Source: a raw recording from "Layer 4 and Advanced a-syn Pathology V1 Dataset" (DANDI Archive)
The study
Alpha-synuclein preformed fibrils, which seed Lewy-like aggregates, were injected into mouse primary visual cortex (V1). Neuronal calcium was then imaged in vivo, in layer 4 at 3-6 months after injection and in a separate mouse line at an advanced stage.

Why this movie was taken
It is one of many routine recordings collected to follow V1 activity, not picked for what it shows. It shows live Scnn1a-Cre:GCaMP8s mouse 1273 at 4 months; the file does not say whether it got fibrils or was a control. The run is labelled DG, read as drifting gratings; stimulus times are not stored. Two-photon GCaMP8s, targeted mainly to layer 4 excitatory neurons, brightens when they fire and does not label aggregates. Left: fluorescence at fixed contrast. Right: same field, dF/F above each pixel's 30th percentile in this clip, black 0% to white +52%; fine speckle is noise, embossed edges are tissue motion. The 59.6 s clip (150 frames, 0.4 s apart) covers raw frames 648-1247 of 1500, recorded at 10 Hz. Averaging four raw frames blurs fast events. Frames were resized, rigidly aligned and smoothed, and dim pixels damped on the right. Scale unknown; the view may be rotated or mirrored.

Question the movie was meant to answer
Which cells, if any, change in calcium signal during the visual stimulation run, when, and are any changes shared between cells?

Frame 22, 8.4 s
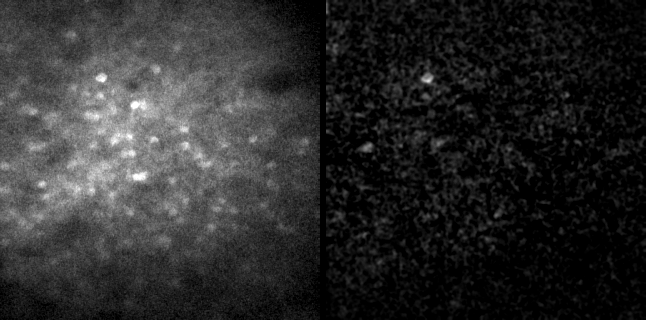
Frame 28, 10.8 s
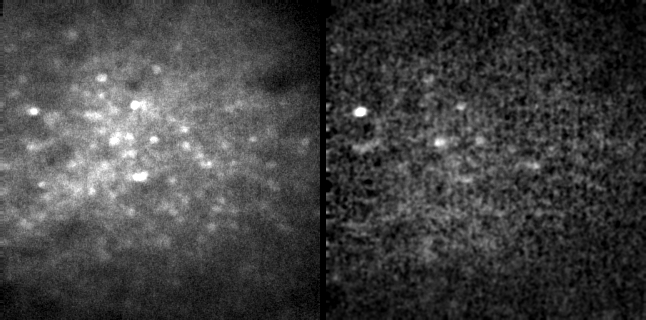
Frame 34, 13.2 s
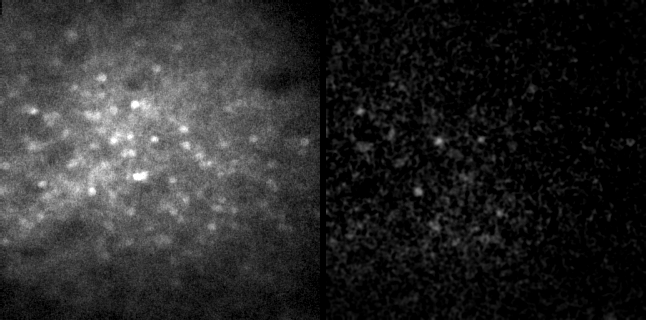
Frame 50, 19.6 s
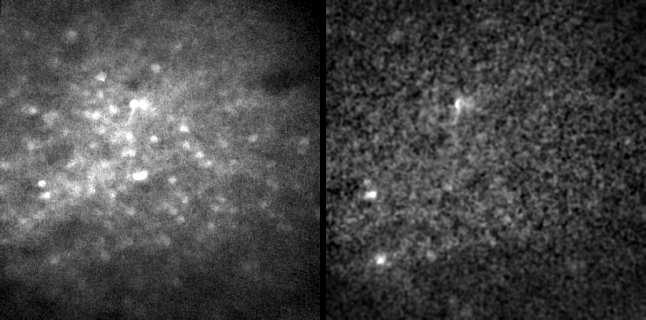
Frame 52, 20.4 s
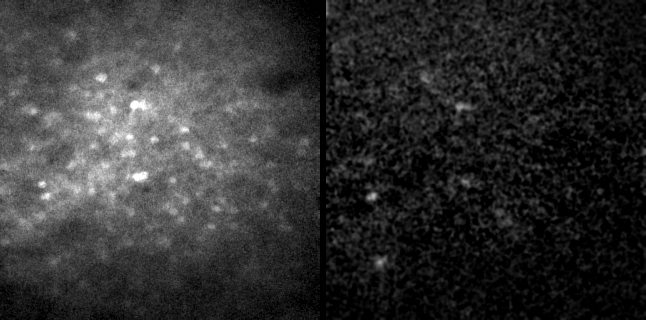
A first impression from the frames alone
The same combinations of neurons recur about 32 s apart, or eight 4 s cycles. Frames: the upper-edge cell fires at 8.4-9.2 s and again at 40.4-40.8 s, with the central soma active around it both times. The top neuron and the lower flank neighbour are raised together at 19.6 s and again at 51.6 s, in the same positions. Both repeats fall close to 32.0 s apart. The notes list these as separate events and do not report the shared lag. Inference: with one grating per 4 s cycle, 32 s would be one pass through eight conditions in fixed order, so two different ensembles would be repeating their stimulus responses. An internally repeating sequence is a less likely rival. Against it: the outlying cell (9.6-11.6 s), the 0.0 s responders and the lower soma (26 s) have no clear partner event 32 s later, the top neuron was not strong 32 s before 46.8 s, and both matches could be chance given many cells and events.

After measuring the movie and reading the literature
Some visual neurons fire again 32 seconds later
In a mouse's visual cortex a few small groups of neurons light up and do so again 32 seconds later, probably because striped patterns were shown in a fixed order that repeats every eight four-second steps, although only a minority of cells repeat and the stimulus record is missing.

Visual cortex cells are choosy: each answers some stripe directions and ignores others. If the directions come in a fixed order, the same cells should light up once per pass. The reader saw two such returns about 32 s apart and guessed eight 4 s conditions. The guess is probably right, but the evidence is thinner than two neat pairs suggest.

Two tests that would decide it cannot be run: there is no stimulus log, and only 600 of 1500 raw frames are available. One that could be run came out against it. Counting separate events, only 7 of 52 eligible cells repeat 32 s later, no more than chance (p=0.24).

Two of the four named cells do repeat clearly. The upper-edge cell rises 38% at 8.8 s and 34% at 40.8 s, the lower flank cell 35% and then 21%. The top neuron and central soma pair loosely, as both are active at other times.

A graded comparison of the whole population is more favourable. The field pulses every 4 s in all six movies, so I compared 32 s with other multiples of 4 s. Similarity peaks at exactly 32.0 s (corrected p 0.001-0.002), also without the named cells (p 0.016-0.023), provided slow drift is filtered out. Among five other movies the same peak is clear in one, from a different mouse, suggestive in two and absent in two.

A second run proved to show the same patch of cortex. Its cells follow a time pattern shared with this run, offset by 2.8 s, beyond shuffled cells and shuffled time blocks (corrected p 0.0085 or lower). The match returns at 29.2 and 61.2 s (p 0.001 and 0.011). But 24 s steps do equally well in the 50 shared active cells and 16 s steps tie when all 185 regions are used, so this comparison supports a shared order more firmly than a 32 s pass.

What is seen is a modest cell-specific recurrence at 32.0 s on a 4 s rhythm. That stimuli cause it, that they are gratings and that there are eight is inferred. Averaging four frames could blur events, not create this repeat, but the excerpt holds fewer than two passes.

The nearest paper opened, PMC8397766, showed twelve gratings in order and found recurring responses. The biology here is ordinary; what is left as new is a clue to these files' missing stimulus schedule. No source paper was found (searches 14, 15, 17, 21, 27). Nothing bears on alpha-synuclein, because the injection is not stated.

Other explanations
Chance, or a stimulus repeating at some other interval: for, event count p 0.24 in main, two movies without it, 24 s and 16 s teeth competing in the cross-run test; against, corrected p 0.001-0.002 in main, same lag in mouse 1004. About 17%. This includes a pseudo-random order that happened to repeat conditions 32 s apart.

Internally generated sequence: for, nothing direct; against, exact multiple of a 4 s rhythm, the same lag in another mouse, and a cell-specific pattern shared by two recordings. The -2.8 s offset comes from one pair of runs and is weak evidence of stimulus locking by itself (a random offset this close within 32 s has about an 18% chance). About 3%.

Movement, arousal or tissue motion: against, shared signal removed, shifts <=0.5 px, match depends on cell identity (mean fold correlation 0.124 same cell, 0.006 different cell; 30% v 13% above 0.3). Stimulus-triggered movement is not excluded. About 4%.

Duplicated frames or display processing: against, amplitudes differ between passes and mean similarity is only about 0.1. <1%.

Fibril effect: untestable, injection unknown.

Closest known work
PMC8397766 (passages opened), the nearest: mouse V1, 12 grating directions presented in order, 2 s on and 4 s grey, 8 repeats. Same: ordered gratings give responses that recur each pass. Differs: 72 s pass, GCaMP6s, no fibril study. What is left as new is only the inferred 32 s schedule of these files.

PMC7092962 (passages opened): most layer 4 cells respond to gratings, usually 16 directions, 6.5 s on and 13 s blank. Differs in timing; no sequence analysis.

PMC8643497 (passages opened): fibrils seeded in striatum raise activity and whisking-related correlation in somatosensory layer 2/3. No visual stimulus or recurrence analysis.

PMC8376248 (search opening only; not opened): evoked and spontaneous layer 2/3 ensembles lasting weeks.

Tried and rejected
- Thresholded event count: no excess at 32 s in main (p 0.24), 16239127 (0.52), 16239124 (0.38), 16238750 (0.12) or 16239176 (0.98); excess only in 16239359 (48 hits v 27.6 expected, p 0.015). It is less sensitive than the graded measure but counts against a strong claim.
- Similarity without high-pass: dominated by slow drift.
- Left-panel trace of the top neuron: saturated.
- Main against the 3-month run 16239124: no reliable registration (r 0.12).
- Stimulus locked identically to recording start: the cross-run match at zero offset is negative, and 4 s phases across six movies align only loosely (R 0.69, p about 0.056).
- Cross-run folding over 20-48 s did not single out 32 s.
- Following the four named cells into 16239127: 2 of 4 are active in both runs (top, central); only the top neuron's phases overlap, anecdotally.
- Reading the 20 s peaks as opposite directions: not tested, not claimed.

